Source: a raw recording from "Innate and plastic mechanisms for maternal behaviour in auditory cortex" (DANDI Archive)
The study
Mouse pups away from the nest emit ultrasonic distress calls, and virgin females can learn to retrieve them while co-housed with a mother and litter. The authors imaged calcium in excitatory or inhibitory neurons of the auditory cortex of female mice while playing tones, pup calls and calls morphed in tempo.

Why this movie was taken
It is one of many recordings made before co-housing and at stages after first retrieval, to compare sound responses. This virgin C57BL/6 female was imaged in vivo 6 days after her first retrieval. The single grey panel is two-photon imaging of a calcium indicator (type not recorded) in excitatory neurons; a cell brightens as calcium rises with firing. Prototypical calls (most common interval between syllables) and non-prototypical calls were played; the label suggests j8a (prototypical), j1a and j3a (non-prototypical). Sound times are not stored, so no brightening can be tied to a call. The clip is 59.14 s, 232 frames about 0.26 s apart, from raw frames 75-308 of 1220. A 3-frame running mean (0.8 s) blurs fast changes. Contrast is fixed; motion and bleaching are uncorrected. Scale is unknown and the picture may be rotated or mirrored. The excerpt was not chosen for its content and may be uneventful.

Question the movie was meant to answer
Do excitatory neurons in auditory cortex respond to prototypical and non-prototypical pup calls at this stage of co-housing, and which ones?

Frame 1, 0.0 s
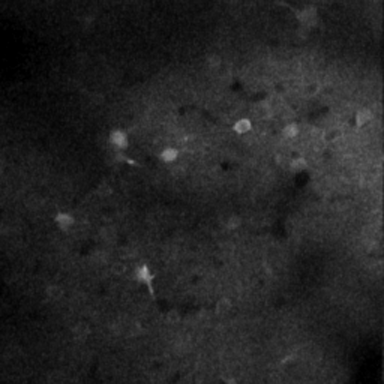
Excitatory neurons of the auditory cortex, probably mostly pyramidal cells, sit here in a living mouse among their own dendrites and incoming axons. In other work, sound-driven input from the thalamus and neighbouring cortical cells depolarises such neurons. Each spike opens voltage-gated calcium channels, and the indicator brightens as it binds the incoming calcium, then fades over hundreds of milliseconds or longer as pumps clear it. Local inhibition usually keeps responses sparse and selective. The experiment asks which of these cells are driven by pup calls at the usual syllable tempo and which by altered tempos, six days after this female first retrieved a pup.

For now, about half a dozen cell bodies stand out from a dim, diffuse neuropil. One is a bright ring around a darker centre, as expected when indicator stays out of the nucleus. Two nearby somata look filled, perhaps because they are cut off-centre or have indicator in the nucleus, which can accompany heavy expression. A lower cell extends a short, tapering process, probably a dendrite. The dark spots and bands are probably blood vessels or unlabelled cells. Resting brightness mixes indicator amount with calcium, so this single frame cannot show who is firing; it sets the baseline.

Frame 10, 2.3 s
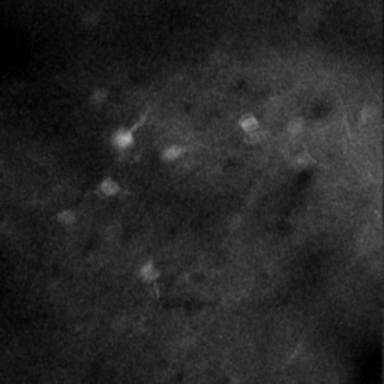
Several neurons are already changing their calcium before the tissue moves. Up to about 1.5 s the dark vessel-like profiles and the soma to the right of the ring cell hold still, yet the central soma brightens by roughly a third within 0.8 s and then starts to dim. Over the same stretch the ring cell loses about 40% of its peak signal. A few spikes opening calcium channels in one cell, and pumps clearing calcium in the other, would explain opposite changes in neurons that stay in place. The upper-left soma also begins to brighten, a thick process probably being its dendrite, and a faint ring-shaped soma with short processes appears below it.

From about 1.8 s a jerk, probably the mouse breathing or shifting, displaces and blurs all the cells, so the further rise of the upper-left soma and the one below it mixes calcium with movement. A second soma with a short process also becomes faintly visible touching the ring cell's lower right, while the cells around stay mostly single. It is therefore probably a second neuron, not a doubled outline.

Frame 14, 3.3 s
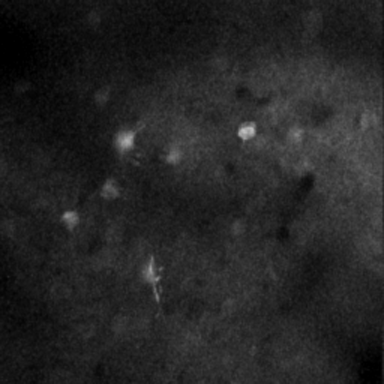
The cortex is moving fast beneath the imaging plane, and averaging across that movement blurs the neurons, so most of this interval cannot be read as firing. The lower neuron shows this best: its soma and process look stretched into a long, thin line, probably including a dendrite, and then broken into pieces by 3.3 s. The former ring cell and the soma to its right stretch the same way at 3.1 s, so this copy above the ring cell is a doubled outline. The faint body at its lower right around 2 s was different, because it lay in another direction and appeared when other cells were single.

The former ring cell is brighter by 3.3 s than at any time before the jerk. Doubling spreads a cell's light and can only dilute it, so calcium entry is a reasonable reading, although a new cut could also contribute. The lowest-left soma brightens between 3.1 and 3.3 s, too close to the peak of the jerk to separate calcium from focus. The upper-left soma and the one below it begin to dim as the movement continues.

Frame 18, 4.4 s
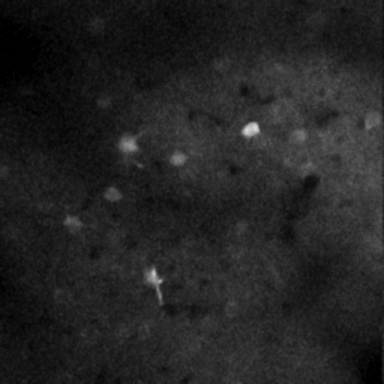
The cortex settles, and it brings back much the same anatomy as at the start, displaced a little sideways. The thin, curved dark profile between the upper somata and the dark band below the lower neuron, probably small vessels, regain the outlines they had at 0 s, so they were blurred by the jerk and have not newly entered the plane. A slight difference in depth remains possible.

Against that background the former ring cell is now about twice as bright as before the jerk, with its dark centre hidden. It goes on rising to about 4.1 s as the landmarks settle, so raised calcium is the likelier explanation, with indicator in the nucleus or light from above and below filling in the ring. The lower neuron regains one soma and one continuous process and is also brightening. The lowest-left soma falls back toward its earlier level and the soma below the upper-left cell fades gently, as expected of calcium clearance after brief activity, although movement blurs how those rises began.

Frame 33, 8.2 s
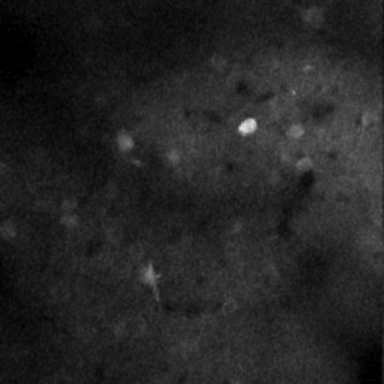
Individual neurons fire and recover on their own timetables while the vessels and the soma to the right of the former ring cell change little. The star-shaped lower neuron nearly doubles its signal between 3.8 and 5.1 s, then falls by about half by 8.2 s, a fast rise and slow fall that fits spikes followed by pumping of calcium out of the cytoplasm. The soma below the upper-left cell fades smoothly, with a time constant near 4 s, which also looks like clearance. The central soma dims slowly.

The former ring cell behaves differently: it dips around 6 s, then climbs by more than half by 7.7 s and stays high. New spiking is the likely cause of the climb, because its neighbours do not rise with it. Small sideways slips near 5.9, 7.4 and 8.2 s probably add to the irregularities in all these cells, and a slight depth change cannot be excluded. By 8.2 s faint somata also appear at the far left and upper right, possibly weakly active cells.

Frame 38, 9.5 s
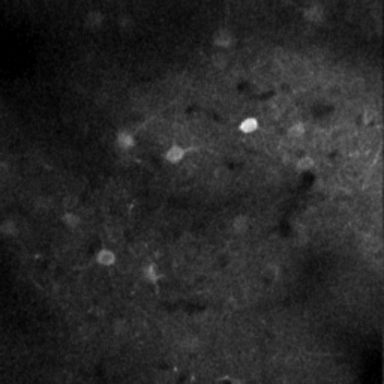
Many neurons are switching on together, probably because a shared input reaches this patch of cortex. The central soma begins a steep rise at about 9.2 s and is sharp by 9.5 s, with a process, probably a dendrite, toward the brightest cell. A neuron left of the star-shaped one is absent at 9.0 s, faint at 9.2 s and a clear ring at 9.5 s, as expected when calcium enters the cytoplasm of a cell whose nucleus holds little indicator. Thin processes, probably dendrites and axons, light up across the field in the same half second, and the diffuse neuropil starts to brighten as well.

The vessel-like profiles keep their shapes through this, and the brightest cell and its right-hand neighbour hold their level, so a sudden change of depth is the weaker explanation. The star-shaped neuron goes on dimming after its earlier peak. The shared input could be a sound, a change in arousal or the start of a movement; the recording cannot say which.

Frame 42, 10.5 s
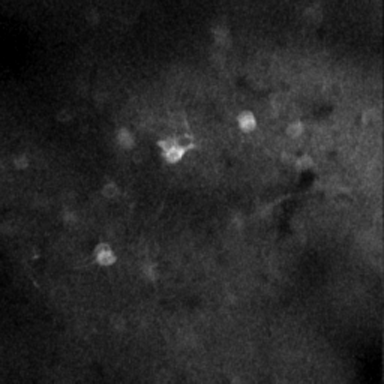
The coordinated burst reaches its peak, with calcium high in somata, dendrites and neuropil at once. From 9.2 to 10.2 s the central soma brightens about fivefold without changing place, and a fan of thin dendrites lights up from it, which fits spikes spreading back into the arbor. The neuron left of the star-shaped one peaks at the same moment, with short processes of its own. The diffuse neuropil rises by a quarter or more, so many axons and dendrites too fine to resolve are probably active too. The vessel-like profiles keep their outlines until the jerk.

The central soma's pale nucleus is clearest at 9.7 s and hidden by 10.2 s, and the other neuron loses its dark centre in the same way. Indicator in the nucleus, responding as calcium reaches it, could fill the ring, as could glare from very bright cytoplasm.

At 10.5 s a jerk begins and gives the central and lower-left somata second outlines. The brightest cell's dip at that moment is partly dilution by this doubling. That the animal moves about a second after the burst begins makes arousal or preparation for movement a possible cause, alongside sound.

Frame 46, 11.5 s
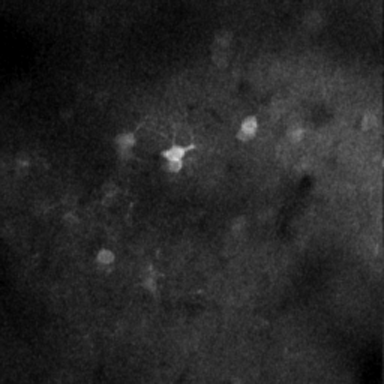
The burst outlasts a jerk of the tissue: the central neuron is still loaded with calcium when its outline becomes single again. Its soma at 11.3 s is as bright as at its 10.2 s peak, and its dendritic fan is still lit, so the apparent dimming between those times came from doubling rather than clearance. The second outlines seen at 10.5 s persist through 11.0 s and are gone by 11.3 s, which fits a displacement of about one frame spread over three by averaging. At 11.5 s the central, upper-left and brightest somata gain copies on the opposite side, a jerk the other way.

The neuron left of the star-shaped one has lost about a third of its signal between 10.2 and 11.3 s, when both neurons are single. That is probably calcium being cleared after a shorter bout of firing, though depth may not be identical between jerks. The oblique process beside the probable vessel disappears, and the neuropil also falls from its peak, as expected if the shared burst is ending while the central neuron goes on.

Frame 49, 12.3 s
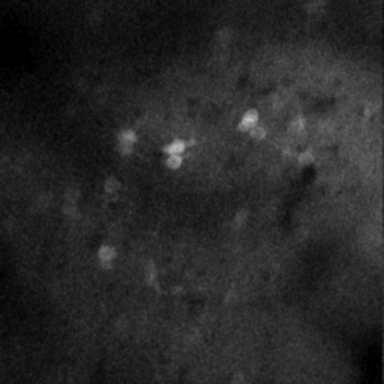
The cortex is moving sideways beneath the imaging plane, so the apparent relay of brightness between two touching cell bodies is one central neuron seen at two positions. From 11.5 s its lower outline brightens as the upper one dims through 12.0 s, then the balance reverses at 12.3 s. That order fits a displacement of about two frames followed by a return, blended by averaging, and the upper-left, lower-left and former ring cells double the same way. The two outlines differ slightly in shape, so depth probably changed too. The loss of the central neuron's thin processes by 12.0 s is mainly blur and says nothing about calcium in its dendrites.

At 12.3 s a round soma stands beside the former ring cell, touching its lower right, where a faint soma also appeared around 2 s. It is a second neuron that has become brighter, but during a jerk this large firing and focus cannot be separated. The soma at the end of the probable vessel has been visible since the start and merely comes out of the blur. No isolated calcium transient can be read here.

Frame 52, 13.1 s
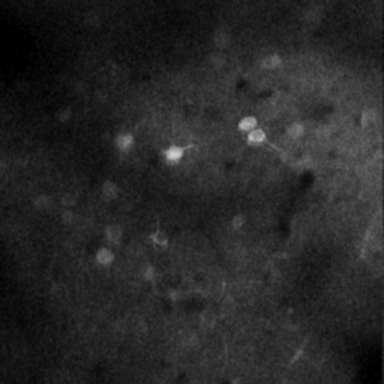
A neuron touching the former ring cell on its lower right becomes a firing candidate, although the tissue is still settling from the last jerk. Its soma brightens about 1.6-fold from 12.5 to 13.1 s as a ring around a paler nucleus, and a straight process, probably a dendrite, becomes clear toward the probable vessel. It is a different cell from the soma standing further to the right, which stays visible and unchanged. Calcium entering soma and dendrite during spikes could produce this, but sideways movement continues until about 13 s, so a sharper cut may add to it.

A dim ring-shaped neuron with a thin process, above the star-shaped one, rises from nothing to a clear outline over the same half second. It is another possible transient that began before the cortex was still.

The central neuron's two outlines become one bright soma by 12.5 s, confirming a single doubled cell. It stays bright through 13.1 s, so calcium entry from the earlier burst has probably not yet been fully cleared.

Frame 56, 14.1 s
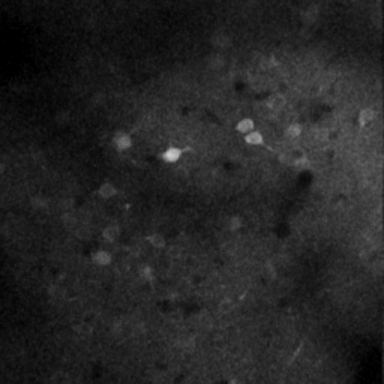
The cortex comes to rest, and three neurons now dim together as if clearing calcium. The former ring cell loses nearly a third of its signal between 13.3 and 14.1 s, its touching neighbour about a fifth, and the dim ring-shaped neuron above the star-shaped one about a third. They stay in place and keep their outlines, while the curved dark profile between the upper somata, the probable vessel and the dark band below stay sharp. That pattern fits pumps lowering calcium after recent spiking better than a change of depth, which should alter the vessels as well. The neighbour's pale nucleus fills in at the same time, but small residual movement makes that hard to interpret.

The central neuron holds its brightness over this second while others fade, so it is either still firing or clearing calcium more slowly. Its process and that of the neighbour remain visible as short stubs. A faint ring-shaped soma above and to the right of the touching pair becomes easier to see now that the tissue is still.

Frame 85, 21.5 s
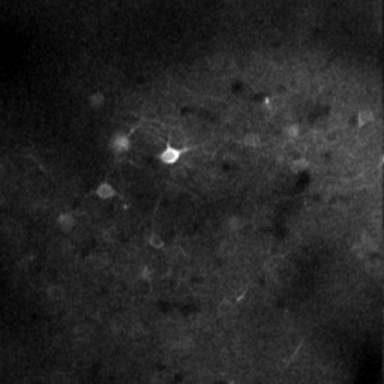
With the tissue nearly still, neurons now fire one after another, each rising within about a second and fading over several. The former ring cell's glow falls away almost exponentially, with a time constant near 2 s, and its touching neighbour has a second, smaller rise at about 15 s before fading too. The soma beyond the upper-left cell lights at 14.6-16 s. The lower-left and star-shaped neurons follow between 16 and 18.5 s, and the soma below the upper-left cell at about 20 s. The vessels and the steady soma right of the former ring cell keep their outlines, so spikes followed by calcium pumping explain this sequence better than drift. Half-decays of about 0.5-1.8 s are reported for virally expressed GCaMP6s (PMC4177405); the indicator here is unknown, and slower fades suggest firing that tapers off.

The central neuron is the extreme case. It dims with a time constant near 7 s to 20.7 s, then triples its signal within a second. Its dendrites light with the soma, as expected of spikes invading the arbor, and the nucleus stays paler than the rim at first.

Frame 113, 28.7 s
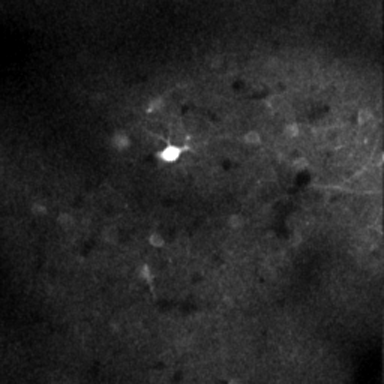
The central neuron keeps its calcium high, probably through repeated spiking. Its soma dips slightly by 23.8 s, brightens again over the next second and stays at the display's limit from about 25 s, which hides the size of further changes. Its dendrites are not saturated and show more: they dim by 26 s, brighten at about 26.6 s and again toward 28.7 s, so fresh bursts of calcium entry probably continue behind the flat soma. The pale nucleus is now hidden by saturation or by calcium-bound indicator inside it.

Other neurons take brief turns. The ring-shaped soma above the star-shaped neuron rises twice, peaking near 24.8 and 27.9 s. The star-shaped one brightens near 24 s and more strongly at 27.6 s, with its descending process. The upper-left soma peaks at about 23.6 s, then fades with a time constant near 3 s, as does the soma below it. A long thin process beside the central soma lights at about 27.5 s and fades within two seconds. The vessels hardly change, so these are probably calcium signals rather than the tissue bobbing.

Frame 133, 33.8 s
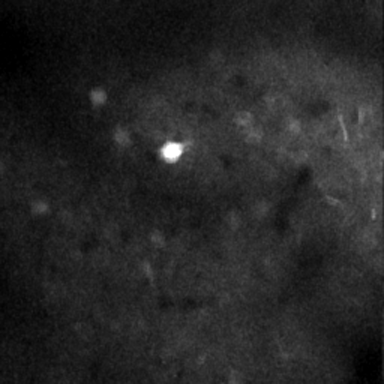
The central neuron's dendrites show a strong new wave of calcium while its soma stays at the display's limit. The branching fan roughly doubles its signal between 28.7 and 30.2 s, then fades over several seconds. Spikes travelling back into the arbor and opening calcium channels there, followed by clearance, would do this; the vessels around it do not change, so a new cut is the weaker reading. The soma's constant brightness therefore hides continuing bursts rather than showing one steady level.

The ring-shaped soma below fades as its earlier signal clears, then fires again between 31.7 and 32.8 s. The soma beyond the upper-left cell rises over the same second, and a far-left soma brightens from about 31 s. Thin straight processes near the right edge light from about 32.5 s.

Only from about 32.6 s does the tissue move quickly, blurring the vessels. By 33.8 s this probably accounts for the central soma's rounder outline and part of the loss of its branches. The former ring cell begins to brighten in these last frames, but the movement makes its onset hard to judge.

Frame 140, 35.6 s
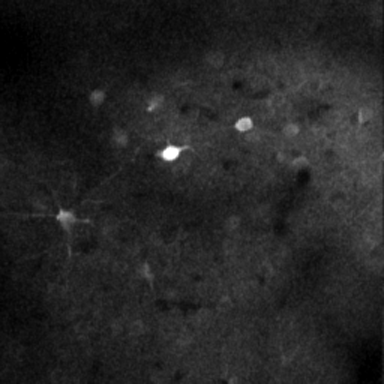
Two neurons load with calcium as the cortex settles after its jerk. The former ring cell climbs steadily from about 33 to 35.3 s, first as a pale-centred soma and then as a compact, bright body. The lower-left neuron rises from almost nothing at 33.8 s to a peak at 35.6 s, and its radiating dendrites become visible with the soma. Both rises start during the movement, so focus may shape their beginning. But both go on growing after about 34.8 s, when the vessels between the upper somata are sharp again, which favours spikes filling soma and arbor with calcium. Arousal or movement of the animal could have driven them, since they follow the jerk so closely.

The straight processes near the probable vessel go dark over the same second, and the far-left soma fades, as brief calcium signals would when firing stops. The central neuron stays at the display's limit, but its dendritic fan continues to dim, so calcium in the arbor is being cleared even though the saturated soma cannot show it.

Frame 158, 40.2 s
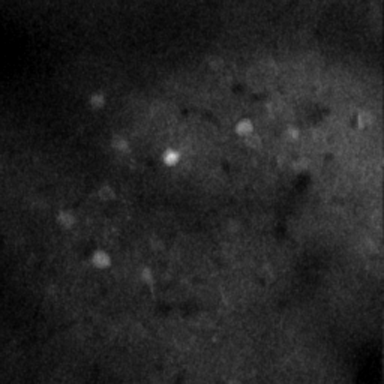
The central neuron is clearing calcium at last. Its soma comes off the display's limit at about 37 s and loses roughly a third of its signal by 39.7 s, while its dendrites have already returned to baseline, as expected of thin branches that empty faster than the cell body. Its outline and the vessels stay the same, so pumping after spiking slows is the likely cause.

Neighbours act independently. The former ring cell dips at 36.4 s, nearly doubles by 37.9 s and then decays with a time constant of about 2 s. The star-shaped neuron brightens near 38 s with its process. The lower-left neuron's arbor fades along with its soma after the earlier peak, again a calcium decay rather than a loss of focus. A neuron between these last two, the one that took part in the burst at 10 s, goes from dark to bright between 38.4 and 39.4 s with a short process, while the vessels hold still: a clear transient.

A small sideways slip at 40.2 s rounds the central soma, but the former ring cell's dimming began before it and follows its own smooth decay.

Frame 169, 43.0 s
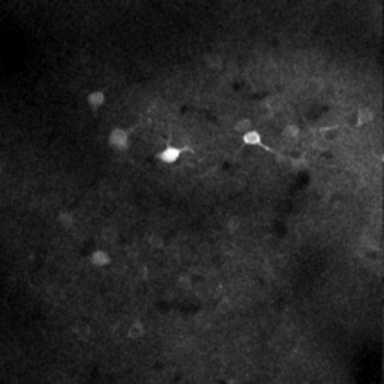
Neurons fire in succession over two seconds. The upper-left soma more than doubles its signal by 41.2 s, and a long, arching process, probably its dendrite, lights with it and fades by 43.0 s. The soma beyond it brightens over the same moments. The central neuron follows: its signal climbs from half to the display's limit between 41.2 and 42.0 s, and its dendrites reappear. Last, the former ring cell's touching neighbour rises about sevenfold from 42.2 s to a bright, pale-centred ring by 43.0 s, with its dendrite lit toward the probable vessel.

After a small slip at the start, the vessels and the steady soma to the right hold still, so spikes opening calcium channels in each cell are the likely cause, and a sweep through depth is not needed. The lag of about half a second to a second between cells could reflect separate inputs or activity passing between them; the frames do not show connections. The former ring cell and the star-shaped neuron fade smoothly as their earlier calcium is cleared, independently of the cells now rising.

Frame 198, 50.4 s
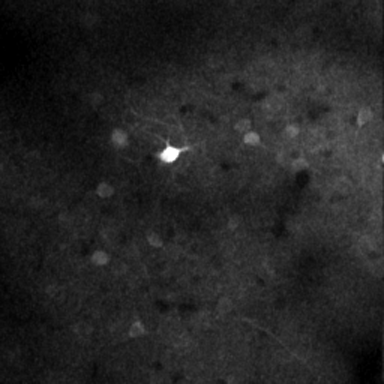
The central neuron fires in repeated bouts, and its neighbours add separate transients. Its soma dims from 43.0 to about 45.5 s, returns to near the display's limit by 46.3 s, dips again by 49.9 s and jumps back by 50.4 s, with the dendritic fan brightening at each rise. Soma and arbor changing together while the vessels hold still is what back-propagating spikes would produce.

The former ring cell's touching neighbour stays high until about 45 s, its pale nucleus filling in, then decays with a time constant near 4 s while its dendrite fades in parallel. This is a calcium decay with no sign of movement.

The rise near 46 s is shared: the upper-left soma, the central soma and the neuron left of the star-shaped one, which shows short processes, all brighten within about a second. A common input is possible. The dim ring-shaped soma and the soma below the upper-left cell follow at about 48 s. The former ring cell rises weakly as a ring at 49.2 s, just as a thin straight process near the right edge flashes for under a second. It lies where one lit at 33 s, so it is probably the same active fibre.

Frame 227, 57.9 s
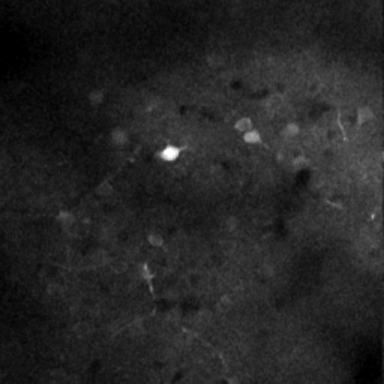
The former ring cell's touching neighbour gives the clearest single transient of the clip. It finishes its earlier decay by 51.7 s, jumps about sixfold between 52.2 and 53.5 s together with the dendrite toward the probable vessel, then fades with a time constant near 4.5 s while staying in place. A burst of spikes opening calcium channels in soma and dendrite, followed by slower pumping, explains this, and the vessels stay sharp throughout. The former ring cell had already faded by 51 s, before the neighbour rose, so the two do not exchange brightness.

The central soma remains at the display's limit, but its dendritic fan peaks at about 51 s and is much dimmer by 53 s, consistent with faster clearance in thin branches. The soma beyond the upper-left cell has a small transient at about 53 s, and the dim ring-shaped soma fires at about 55 and 57 s.

At 57-58 s the former ring cell, the star-shaped neuron and fine processes in the lower field and near the right edge brighten together, while the lower-left neuron just begins to. This looks like a small shared event rather than a new depth.

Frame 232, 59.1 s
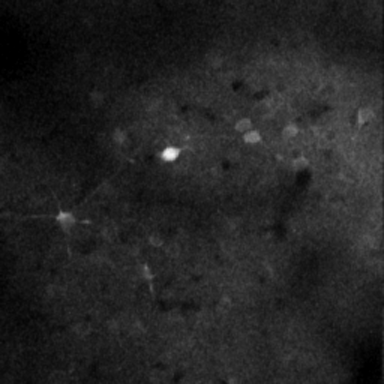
The lower-left neuron fires at the end of the clip and fills its whole arbor with calcium. Its soma rises from almost dark to a bright body between 57.3 and 58.9 s, and dendrites radiating from it light in step. It exposes the same branches as at 35.6 s, as expected when the same cell loads with calcium twice. The vessels and the steady soma to the right of the former ring cell do not change, so a return to another depth is not needed.

Around it the brief shared activity fades: the processes in the lower field and at the right edge go dark within about a second, and the star-shaped neuron starts to dim. A thin fibre between the central neuron and the touching pair lights up, probably a process of an active cell.

The former ring cell's neighbour continues its decay and its dendrite fades, while the former ring cell dims more slowly. The central neuron loses about an eighth of its signal by 59.1 s and leaves the display's limit, which fits calcium clearance. Without sound times, none of these signals can be assigned to prototypical or non-prototypical calls.

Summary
Excitatory neurons integrate sound-driven and local input. Spikes open calcium channels, the indicator brightens, and pumps then return calcium toward rest. Here about ten neurons probably fired at different times, each rising within about a second and fading over several, often with their dendrites. The tissue jerked around 2–4, 10.5–13 and 33–35 s, but between jerks the vessels and a steady soma kept their outlines, so most changes are better explained by calcium than by depth. A coordinated burst at 9–10.5 s lit the central neuron, a neuron left of the star-shaped one, many fine processes and the neuropil. The central neuron decayed from 14 to 20.7 s, tripled by 22 s, sat at the display's limit from about 25 s, decayed at 37–41 s and then fired in repeated bouts. The former ring cell was bright at 4–10 s and at 35–39 s. Its touching neighbour, a separate neuron, had large transients at 42–43 and 52–53.5 s, with decay constants near 4 s. The lower-left, star-shaped, upper-left and dim ring-shaped neurons added smaller ones.

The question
The movie does not answer the question. It partly shows that many excitatory neurons here were active at this stage, mostly one by one and occasionally together (9–10.5, 46 and 57–58 s). Without sound times, none can be called a responder, a shared event cannot be told from arousal or movement, and prototypical calls cannot be compared with non-prototypical ones. Activity during the jerks is uncertain, slight depth changes cannot be excluded, averaging blurs onsets, and saturation hides the central soma's peaks. One excerpt from one animal cannot show whether co-housing changed responses. Aligned sound times, motion correction and repeated trials are needed.

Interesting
1. The central soma looks constantly bright from 25 to 37 s, yet its unsaturated dendrites rise and fall, with peaks near 26.6 and 30 s. Repeated bursts are likelier than one stuck, high level. It also fell to low levels at about 8 s and in another recording of the same field on the same day, which argues against a damaged cell; I am fairly sure. Unsaturated imaging or targeted recording would test this.

2. The lower-left neuron lights the same radiating arbor at 35.6 and 59.1 s, soma and branches in step, while the vessels stay put. Spikes invading the whole dendritic tree are the likely cause; I am fairly sure. A simultaneous calcium-insensitive marker would exclude movement.

3. A thin fibre near the right edge flashes at about 33, 49 and 57.6 s, each time as the former ring cell begins to rise or is rising. They could belong to one neuron or one ensemble, but three coincidences, one during a jerk, leave confidence low. The rest of the recording and tracing of the fibre would test it.

